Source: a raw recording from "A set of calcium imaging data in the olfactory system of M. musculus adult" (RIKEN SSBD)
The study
The authors use in vivo two-photon calcium imaging at several stages of the adult mouse olfactory system (sensory neurons, their axon terminals in glomeruli, mitral/tufted cells) to compare activity during nasal airflow and during odors at several dilutions.

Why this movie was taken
It is one trial of a concentration series with octylamine, 'Pna' (probably phenethylamine) and blanks. The mouse is alive and tracheotomized, with artificial sniffing (one cycle per 0.6 s, inferred). Mitral/tufted cells of the olfactory bulb, inferred to be dendrites in glomeruli, express GCaMP3 (brighter when calcium rises). Odor: octylamine 1:900, read from the file label. Odor times are not recorded; onset at about 55 s is inferred from sampled trials of the series. Both panels show the same 509 x 24 µm strip. Top: fluorescence, lightly smoothed. Bottom: blurred dF/F against the 48-53 s mean; black no change, red +30%, yellow +80%, white +150% or more, blue -25%, cyan -50%. Frames are 0.106 s apart, each the mean of 3 scans, covering 48.0-69.8 s of a 73 s recording. Motion and bleaching are not corrected.

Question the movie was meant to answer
Does fluorescence along the strip change during the trial, and if so where, when and in which direction?

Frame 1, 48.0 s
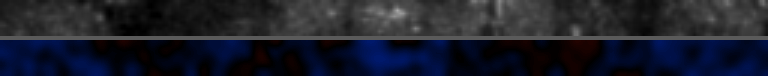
The strip crosses the glomerular layer of a living mouse's olfactory bulb, where mitral and tufted cells probably spread their apical dendritic tufts inside glomeruli. Each glomerulus collects axons from sensory neurons that share one odorant receptor. Those axons release glutamate onto the tufts, while local interneurons inhibit both partners. When a tuft depolarizes, calcium enters and GCaMP3 brightens, so the signal reports postsynaptic output after local inhibition, not receptor binding itself. Because the mouse breathes through a tracheal tube, the artificial sniff sets nasal airflow. In other work airflow alone drives sensory axons in about half of all glomeruli, and mitral dendrites in more [PMC13116878]. Octylamine, expected near 55 s, will therefore probably reach a bulb that is already rhythmically active, and could excite some glomeruli and suppress others.

At present the tufts are at pre-odor baseline. Bright, grainy patches of neuropil alternate with dim gaps, which suggests several glomeruli. A dim gap need not be empty periglomerular tissue: in other trials of this series, the second odor excites a compact block about 65 µm wide within the long gap, probably a weakly labelled glomerulus. Calcium sits slightly below the 48–53 s mean across much of the strip, most clearly in the brightest patch. This could be the trough of a sniff-locked cycle, but noise or slight tissue motion could produce the same pattern, and one frame cannot separate them.

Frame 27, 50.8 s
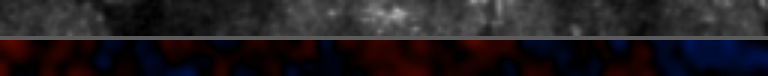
The tufts stay at pre-odor baseline, but several glomeruli beat with the artificial sniff. In both end patches and the central one, calcium swings about 5–7% either side of the reference once every 0.6 s, with crests near 48.2, 48.8, 49.4, 50.0 and 50.7 s and no drift. No glomerulus has begun a sustained response.

The rhythm is not shared by all tissue. The equally bright patch just beyond the centre varies by only about 1%, and its neighbour on the other side of the centre by less than 2%, while dimmer neuropil beats weakly. Brain motion would be expected to modulate bright neighbours alike, and the strip hardly moves sideways, so airflow reaching mechanically sensitive sensory neurons in only some glomeruli is the likelier drive. A purely depth-dependent shift is not fully excluded.

Now the far end is just below reference after a weak crest, while the central and near end patches are a few percent above it. One weak beat is within the variation of that patch. Any octylamine effect must exceed or outlast these swings.

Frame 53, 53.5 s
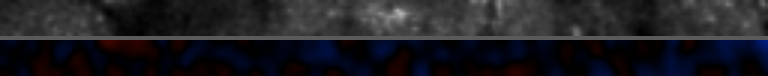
The tufts are still at pre-odor baseline, and no glomerulus holds a response. The 0.6 s beat simply continues: calcium in the near end, central and far end tufts crests near 51.2, 51.8, 52.4 and 53.1 s and falls to about 5–9% below reference in between. The far end, weak at 50.8 s, is back in step on the following beats, so its low reading was one small pulse and no evidence of suppression.

The three patches crest within about 40 ms of each other, the near end first and the centre last. Airflow that activates many sensory neurons at once would do this, with receptor or circuit differences setting the small lags. The patch beyond the centre still hardly takes part, so glomeruli differ in how strongly airflow drives them. A steady cycle of constant size also means there is no bleaching trend and no early octylamine response here.

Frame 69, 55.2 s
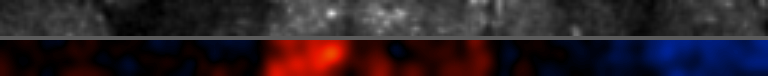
The tufts in one glomerulus, beside the brightest central patch, have begun a strong excitatory response, probably to octylamine. Through 55.1 s their calcium stays within 3% of reference, but in the next 0.1 s it jumps to about 23% above it. This rise spans roughly 50–60 µm and stops sharply at the borders of the patch, as expected if sensory axons sharing one receptor release glutamate onto tufts confined to a single glomerulus. A small bright spot within it rises most, to over 40%, perhaps a dendritic branch.

The adjoining central neuropil is also turning upward, from about 6% below to 6% above reference in one frame. Its airflow beat would be near a trough at this moment, so this is probably the first sign of odor input there too.

The far end patch is about 11% below reference, a little deeper than its earlier dips. It too is due for a trough now, so airflow rhythm explains most of this, and interglomerular inhibition cannot be inferred from one frame. Simultaneous changes in opposite directions make a uniform shift in focus unlikely, and the timing fits the inferred onset, although airflow was not recorded here.

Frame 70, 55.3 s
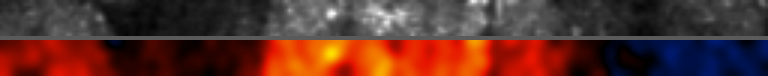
Excitation now involves tufts in several patches, probably several glomeruli recruited by the same octylamine-laden sniff. Within about 0.1 s, calcium in the first glomerulus climbs from about 23% to 46% above reference, and to almost 80% in its brightest spot. The central neuropil jumps from about 6% to roughly 40%, so it follows by less than a tenth of a second. The patch beyond it and the near end patch reach about 20%, while the dim gap before the first glomerulus rises only about 5%.

Because the near end patch rises across that quiet gap, parallel sensory input with different latencies explains the order better than activity spreading between neighbours. In other work, too, odor onset latency is specific to each glomerulus and probably follows its sensory input [PMC6397951]. Receptors with higher sensitivity could drive their glomeruli first, though local inhibition and unequal odor arrival could also contribute. The far end patch stays about 8% below reference at a moment when its airflow beat should be rising, so suppression is possible but unproven. The shared rise far exceeds the baseline beat.

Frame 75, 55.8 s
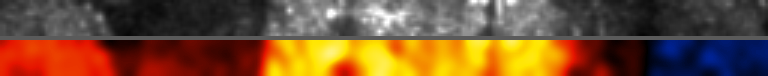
The tufts are now responding in sniff-sized pulses, each building on the last. In the patch beyond the centre, calcium jumps from about 20% to 65% above reference by 55.4 s and peaks at about 70% near 55.5 s. It then falls to roughly 45% at 55.7 s and recovers to about 70% at 55.8 s. The central and near end patches also dip and recover, while the first glomerulus sags less and is already rising at 55.7 s, before the others.

The second rise follows the first by about 0.5–0.6 s, close to the inferred sniff cycle. Each inhalation probably delivers octylamine and a new volley of sensory glutamate, and GCaMP3 decays too slowly to reset between volleys. The repeated lead of the first glomerulus supports receptor-specific latencies; motion alone would not readily produce that order.

The far end tufts stay about 6–12% below reference and miss the crest due near 55.4 s, although every full baseline beat had risen to reference or above. Brief inhibition from excited neighbours could cancel one airflow pulse, but it is a single beat. The dim gap rises too, by about 10–15%, and this could be weak excitation of its own tufts or out-of-focus signal.

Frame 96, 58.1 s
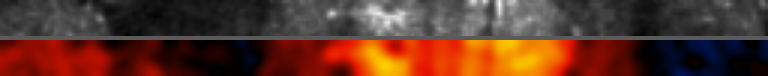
The glomeruli now diverge: the first to respond is also the first to fade, while its neighbours keep firing in pulses at every sniff. The pulse crests in the first glomerulus fall from about 75% above reference at 55.8 s to 69%, 54% and then 47% by 57.6 s, and it is near 16% in the trough at 58.1 s. The central patch instead holds crests of about 93–99% through four sniffs. The patch beyond it peaks highest, near 120% at 56.0 s, and declines slowly to about 90–100% by 57.8 s. Both still hold 50–60% in the current trough.

Repeated sniffs probably keep driving these tufts. Selective fading beside sustained activity argues against odor loss, bleaching or a uniform focus shift; receptor adaptation, presynaptic inhibition of the sensory axons, or lateral inhibition from active neighbours could all explain it, and this signal cannot separate them.

The dim gap fades even more completely, from about 22% at 56.0 s to 2% now, while brighter tissue stays active, so its rise was not mainly light from the strongest patches; it may be a transient response of its own. The far end tufts crest at or above reference again from 56.0 s and beat near their baseline size, so any suppression there lasted about one sniff.

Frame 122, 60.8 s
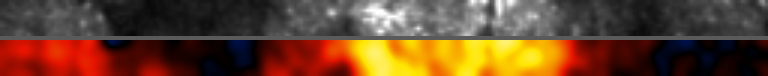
The glomeruli settle into a sustained but unequal rhythmic response, one pulse per sniff. Over five sniffs the central tufts crest steadily at about 82–87% above reference and fall to 42–53% between them, while the patch beyond slips from about 80–90% to 65–80%. Repeated sniffs probably renew sensory glutamate while GCaMP3 decay holds calcium above baseline between them.

The first glomerulus has not shut off; its crests decline gently from about 39% to 26%, which suggests adapted or inhibited input, not odor loss. It leads every sniff, cresting about 70–80 ms before the centre, which in turn leads the near end and the patch beyond by about 50 ms. Relative to the airflow beat, odor has moved the central tufts earlier by roughly 70 ms and left the near end almost unchanged. Each glomerulus thus carries both a size and a timing signal, a possible code for odor identity.

The far end tufts keep their small beat, between a few percent above reference and 9% below, close to its pre-odor size and slightly later in the cycle. Airflow drive explains this without lateral inhibition.

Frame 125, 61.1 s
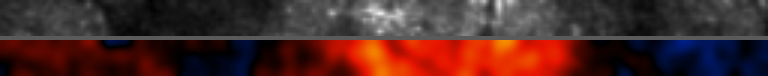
The tufts go through the falling phase of one pulse: calcium probably clears after a sniff-driven volley of glutamate, with no new volley arriving yet. In the central patch and the one beyond, the signal falls steadily from about 65–85% above reference to roughly 30–40% within 0.3 s. GCaMP3 itself releases calcium with a half-time of about 0.13 s at body temperature [PMC4630588], so this fall is somewhat slower than the indicator requires, and calcium may still be clearing or entry tapering off. The part of the signal that remains shows how successive volleys can sum into a plateau.

The near end patch drops from about 26% to 8%, the first glomerulus from about 21% to 10%, and the far end tufts from reference to about 6% below. The dim gap scarcely changes, and the far end dip is no larger than its airflow beat before odor. The smaller falls therefore need no shared loss of brightness, and the far end dip adds little evidence for lateral inhibition.

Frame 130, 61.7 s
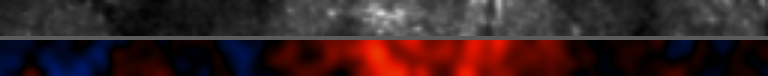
A fresh sniff-driven volley reaches only some of the tufts. In the first glomerulus, calcium jumps from about 10% to 26% above reference by 61.2 s, and the central tufts follow at 61.3 s, reaching about 55–65%. The repeated lead again favours latencies set by each glomerulus's receptor or local circuit. The rise takes 0.1–0.2 s and the fall longer, as expected when brief calcium entry is followed by clearance and GCaMP3 decay.

The glomeruli that crest late in each sniff almost miss this pulse. The near end gets no more than 8%, against 26% one sniff earlier, and sinks just below reference. The patch beyond the centre slides from about 30–40% to 11–15%, with only a rim about 10 µm wide beside the centre brightening. If octylamine is now running out, a shortened or weaker dose could still drive the early, perhaps more sensitive, inputs and fail the late ones; adaptation in the late glomeruli is an alternative. The central tufts are also still falling, already at 20–27%, below any trough since onset.

The far end tufts rise to about 10% above reference at 61.3–61.4 s, at the top of their baseline range, further weakening the case for suppression.

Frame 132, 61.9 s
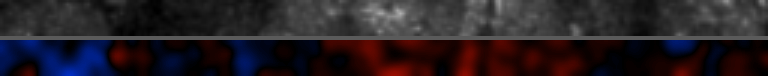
The tufts keep losing calcium when the next volley should be arriving, so the odor-driven plateau is probably collapsing. The central patch falls from about 20–27% above reference to 13–16% and then 6–8%, and the patch beyond it from 11–15% to about 6%. The first glomerulus, which led earlier pulses and should be rising by about 61.8 s, instead sinks to near reference.

With little new sensory glutamate, calcium clearance and GCaMP3 decay would let the summed signal run down; it halves in about 0.15–0.2 s, near the limit set by the indicator. Loss of drive across responding glomeruli fits octylamine ending better than separate adaptation, but a late or weak sniff remains possible.

The near end tufts, excited at onset, now sit about 8% below reference while the far end hovers around it. Uniform dimming would not produce that difference; reduced sensory input or lingering inhibition could, as could local motion.

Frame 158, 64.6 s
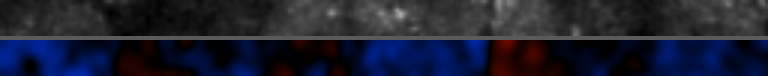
The octylamine response has ended, and the tufts it excited have lost most of their airflow beat as well. Near end and central calcium settles about 8–10% below the pre-odor level, and the 0.6 s beat there shrinks from roughly 5–7% to about 1% at first. The far end, not clearly excited by the odor, still beats at about 5%, so sniffs are still arriving and the loss is specific to certain glomeruli. In a blank trial of the same series, near and central tufts show neither the deficit nor this loss over the same period.

Weaker airflow responses and lower mean calcium together suggest reduced input. Sensory neurons adapted by octylamine may respond less to airflow; in other work, habituation of glomerular odor responses after a 30 s odor was mostly traced to the sensory neurons themselves [PMC4585128]. Inhibition of their terminals could do the same. Bleaching or dimming would not abolish the beat selectively.

Not every excited glomerulus follows: the first hovers within 3% of reference and keeps its small beat. The patch beyond the centre stays about 3% above reference and now beats weakly in opposite phase to its neighbours, perhaps through inhibition driven by airflow.

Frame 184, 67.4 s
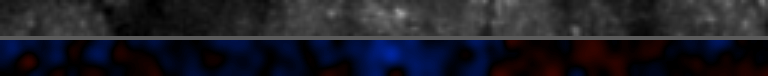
The tufts are slowly regaining their response to airflow. In the near end the 0.6 s beat grows from about 2% to more than 3%, and its mean calcium climbs from about 11% below the pre-odor level to roughly 6% below, with crests now only 2–4% low. The central tufts also beat more strongly, at about 2–3%, but their mean stays about 11% low, so beat and resting calcium recover separately.

This timing fits sensory axons recovering from adaptation, or fading inhibition of their terminals. The persistent central deficit, now about 5 s old, outlasts both a sniff and GCaMP3's decay; lower tuft firing or persistent inhibition could hold it down. A drop of about 3% in the first glomerulus leaves room for slight bleaching or drift.

The far end beats throughout, from a few percent above reference to about 11% below, at its pre-odor size. The patch beyond the centre beats the opposite way each sniff, up to 9% above reference as the far end dips. Airflow-driven inhibition could do this, but so could depth-dependent motion at changes this small; nothing here shows a renewed odor response.

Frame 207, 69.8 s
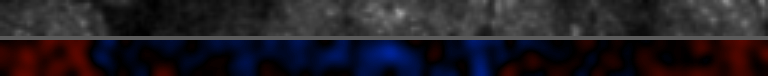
The near end tufts have nearly recovered, while the central tufts stay depressed. Near end calcium beats at about 4%, close to its pre-odor size, around a mean only 2% below reference. Far end tufts keep beating around a mean about 5% low, much as in a blank trial, so that offset is not an odor effect. The rise at both ends in the last 0.3 s, to 4–6% above reference, is the crest of an ordinary airflow beat, with no sign of renewed odor.

The near end's climb back argues against bleaching as the main cause of its earlier deficit, and fits sensory input or inhibition recovering over several seconds. The patch beyond the centre still beats the opposite way, cresting near 9% as the others dip and falling to reference as they rise, which is hard to explain by sideways tilt because both ends move together; airflow-driven inhibition or depth-dependent motion remains possible.

Central tufts average 6–12% low, over 7 s after the collapse, although their beat is back to about half its pre-odor size. In trials where they barely respond they also end 3–4% low, so drift may supply part of this; the rest could be lingering inhibition or reduced firing.

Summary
In each olfactory glomerulus, sensory axons sharing one receptor excite mitral/tufted tufts while local interneurons restrain both; GCaMP3 reports the resulting tuft calcium. Before odor, tufts at both ends and in the centre beat by about 5–7% every 0.6 s, probably driven by airflow, while the patch beyond the centre barely did. At 55.2 s one glomerulus rose about 23%, and by 55.3 s the central patch, the one beyond it and the near end had joined, probably excited by octylamine. Calcium then pulsed once per sniff in every responding glomerulus, with the indicator's decay summing the volleys into a plateau. The first glomerulus faded from about 75% to 26–30% at its crests, while the central tufts still reached about 84% at 60.8 s. The sniff at 61.3 s drove the early glomeruli but largely failed in the near end and the patch beyond, and the response was gone by about 62 s, probably as odor ended. Near end and central tufts then sat about 10% low and lost most of their airflow beat. The near end nearly recovered by 69.8 s; the centre did not.

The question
Yes: fluorescence changes, and the movie answers clearly for the large increases. They begin at 55.2 s in the first glomerulus, appear in the central patch, the one beyond and the near end by 55.3 s, and persist unevenly until about 61.9 s (frames 55.2, 60.8, 61.9 s). The long dim gap rises only about 20% and fades by 58.1 s.

Decreases are smaller. The far end misses one airflow crest at onset (55.4 s), which is weak evidence for suppression. After odor, near end and central calcium falls about 8–10% below its earlier level and the airflow beat there nearly disappears; a blank trial shows neither change. Octylamine as the cause is inferred from timing and from one blank without the response; valve times and airflow were not recorded.

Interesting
1. Timing is specific to each glomerulus. The first leads the centre by about 70–90 ms in every sniff, and the near end and the patch beyond lag the centre by about 50 ms; odor moves the central tufts earlier than their airflow beat. The lags are fairly certain; whether receptor sensitivity or local inhibition sets them is not. Test: image sensory axon calcium across concentrations, with and without GABA-B blockade.

2. After odor, near end and central tufts lose most of their airflow beat for several seconds while the far end keeps its own. Adapted sensory neurons could respond less to airflow, or their terminals could be inhibited; the loss is fairly certain, the cause not, and drift may add to the late central deficit. Test: image sensory axons through odor offset, using more blanks and a calcium-insensitive reference dye.

3. The last pulse, at about 61.3 s, reaches the first and central glomeruli but largely fails in the near end and the patch beyond, which crest later in each sniff. A truncated or weakened final dose may spare only early, sensitive inputs; low confidence, from one cycle. Test: vary the sniff phase of odor offset over many trials.

